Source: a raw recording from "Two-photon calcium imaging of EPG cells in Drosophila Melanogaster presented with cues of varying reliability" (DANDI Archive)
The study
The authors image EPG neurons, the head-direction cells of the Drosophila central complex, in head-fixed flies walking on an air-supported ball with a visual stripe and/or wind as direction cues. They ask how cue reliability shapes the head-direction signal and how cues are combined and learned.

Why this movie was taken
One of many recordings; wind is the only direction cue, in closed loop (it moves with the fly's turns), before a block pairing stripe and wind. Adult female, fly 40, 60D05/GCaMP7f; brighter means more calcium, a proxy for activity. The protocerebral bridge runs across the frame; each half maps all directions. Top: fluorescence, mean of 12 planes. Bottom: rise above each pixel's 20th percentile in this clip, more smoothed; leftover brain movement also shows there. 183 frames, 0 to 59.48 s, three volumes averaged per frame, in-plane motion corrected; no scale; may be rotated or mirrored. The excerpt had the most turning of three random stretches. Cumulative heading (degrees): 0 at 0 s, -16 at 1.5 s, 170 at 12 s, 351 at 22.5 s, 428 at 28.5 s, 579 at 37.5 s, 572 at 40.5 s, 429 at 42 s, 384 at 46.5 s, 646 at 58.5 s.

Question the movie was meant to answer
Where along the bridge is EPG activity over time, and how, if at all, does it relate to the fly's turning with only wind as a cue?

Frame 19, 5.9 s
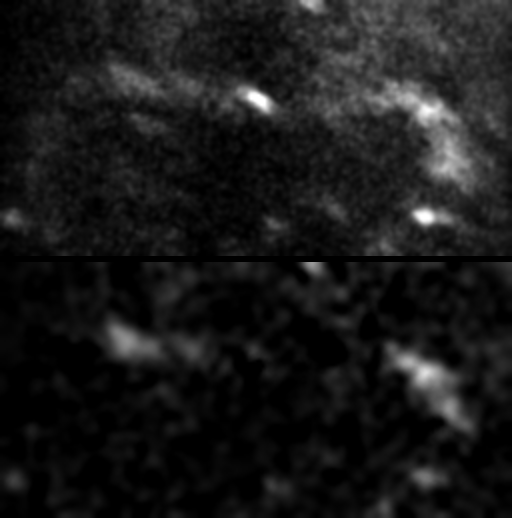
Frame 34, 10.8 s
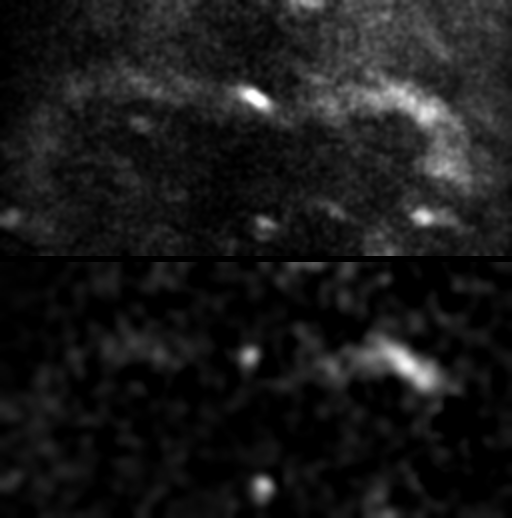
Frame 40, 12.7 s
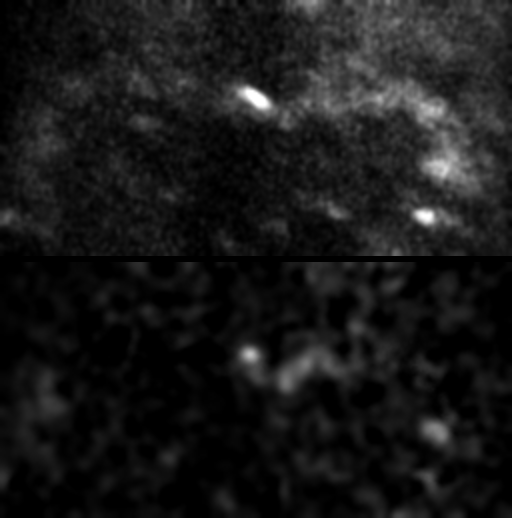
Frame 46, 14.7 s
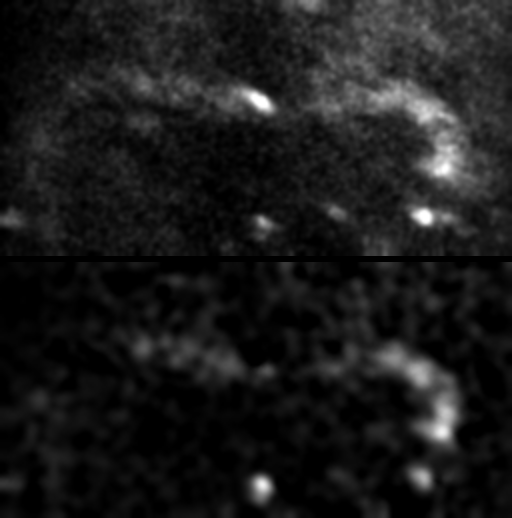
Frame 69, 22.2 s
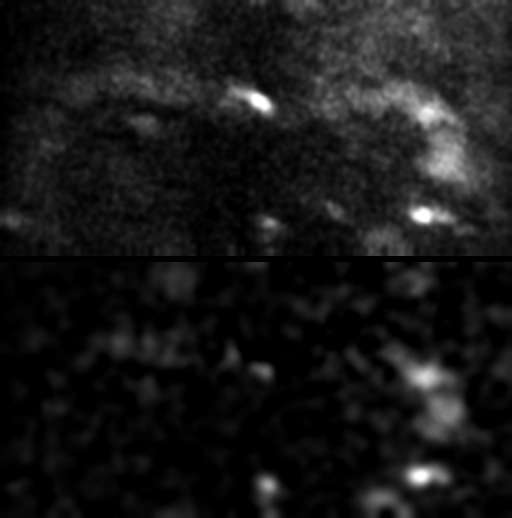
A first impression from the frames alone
Bump strength may follow direction relative to wind, not turn speed. Strong bumps appear at wrapped headings of roughly -10 to 140: 6-9 s, 23-31 s, 41.2-44.8 s and 48.4-49.3 s. Weak, broad profiles appear around 120-220: 11-14 s, 33-38 s and much of 51-57 s. The sudden brightening at 41.2 s came while heading fell from 572 (wrapped 212) to 429 (wrapped 69), so the fly was re-entering the favourable range just as it turned fast. This is an alternative to the notes' turn-speed account that also covers the bright slow-turn epoch. Antennal wind sensing is known to be directional, so uneven ring-neuron drive is plausible, but the absolute wind angle is not given. Bright activity at 15-18.6 s (wrapped about 267-338) and the weak start of this range at 51-54 s blur the boundary.

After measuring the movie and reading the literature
Heading-linked compass brightness is mostly uneven baseline
In one fly for one minute, the compass signal's average difference between headings is about what unevenly bright tissue would give, but two sudden rises remain and their cause, wind angle or movement, cannot be settled here.

The tests this claim needs come first: amplitude against true wind angle with forward speed and bump position controlled, across flies, and a calcium-independent depth reference. None can be run from these clips. What follows concerns one fly for one minute, with five other clips as partial checks.

Seen: in brightness above baseline, the compass bump is stronger at the reader's favoured headings in both bridge halves. The display subtracts a baseline without dividing by it, and resting brightness varies about threefold along the right half and twofold along the left. A bump of constant relative strength would, on this baseline, give a ratio of 1.62; the observed ratio is 1.69. After division, with or without local background removal, the difference is not beyond shifted data. The processing could thus have produced the average contrast. The mean of 12 planes could also mix depth and labelling, and the excerpt, picked for turning, visits most headings only once to three times.

Not explained by gain: two rises. At 41-45 s relative amplitude reaches 1.5-1.8 in both halves with the fastest turn. Of four crossings of headings 55-115, only that one is strong, so heading alone is not sufficient. At 23 s amplitude doubles while the bump hardly moves and the fly turns slowly into the favoured range. This favours the reader, as do two of four position-matched bins; two others show no difference. But an earlier visit to headings 0-30 was weak (0.39).

The turn account is also limited. Without the 41 s event, speed explains nothing here. Across six clips speed adds beyond heading and position in two, both from fly 40; heading adds beyond speed and position in one, F40 post. Four of five other clips have their amplitude peak at the 95th percentile or above of filtered speed, F33 does not, but heading, position and speed are entangled. In F43 amplitude fell to 0.15 near 61 degrees, having been 0.75-0.93 at similar headings, which shows in one fly that heading alone does not set amplitude.

Depth change is not excluded: background below is flat but dark, and haze and one spot rose at 41 s.

Known: EPG amplitude rises with rotational speed, partly through ExR2 dopamine neurons (PMC9729112) and varies with angular velocity (PMC5440168). Wind reaches these cells through R1 ring neurons (PMC7793622). The source paper's passages I read do not test wind angle.

Conclusion: the average heading contrast is most simply uneven baseline; the 41 s surge resembles a published movement effect; the 23 s rise has no tested cause. Wind angle is open but unlikely, about 12%.

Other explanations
Wind-angle-dependent amplitude: about 12%. For: 23 s rise, 2 of 4 position-matched bins, heading beyond position and speed p=0.09 here and p<0.01 in F40 post, heading bins p<0.01 in 3 of 5 others (F43, F31, F34). Against: 3-fold amplitude difference at one heading range in 1 of 4 crossings; 0.39 to 0.83 across visits to 0-30; in F43, amplitude 0.15 near 61 degrees against 0.75-0.93 at 51-62 about 10 s earlier; bump tracks heading poorly in this clip (0.53). || Change of walking, arousal or forward speed at 23 s and 41 s: plausible, untestable, no forward speed given. || Position-specific physiology: position explains 0.13 of dF/F here; cannot be separated from labelling. || Depth shift: not excluded, see controls. || Turn direction rather than speed: the surge is the only large turn of its sense.

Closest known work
PMC9729112 (opened, passages): EPG bump amplitude rises with rotational speed and silencing ExR2 dopamine neurons nearly removes this (Fig. 4d,e); same cells, visual cue, many flies. PMC5440168 (opened, passages): EPG amplitude, not half-width, varies with angular velocity (Fig. 9D,E). PMC7793622 (opened, passages): airflow tuning in E-PGs and, citing Okubo 2020 (not opened), a wind map through R1; not amplitude by angle. PMC12321575 (source, opened in parts): amplitude by cue informativeness. Left as new: nothing established; only the untested wind-angle idea.

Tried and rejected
My own first reading, that heading explains little and gain plus movement covers nearly all: narrowed after a check. Baselines at 5, 15 and 25% were compared: 41-45 s is highest in all, the order of lesser epochs shifts. Turn speed as a general account in this movie: rejected. Not run: regression with forward speed or true wind angle, open-loop wind, a calcium-independent reference; data absent. p values come from 153 circular shifts of one 60 s clip (amplitude correlation time about 2.3 s) with no correction for many tests.

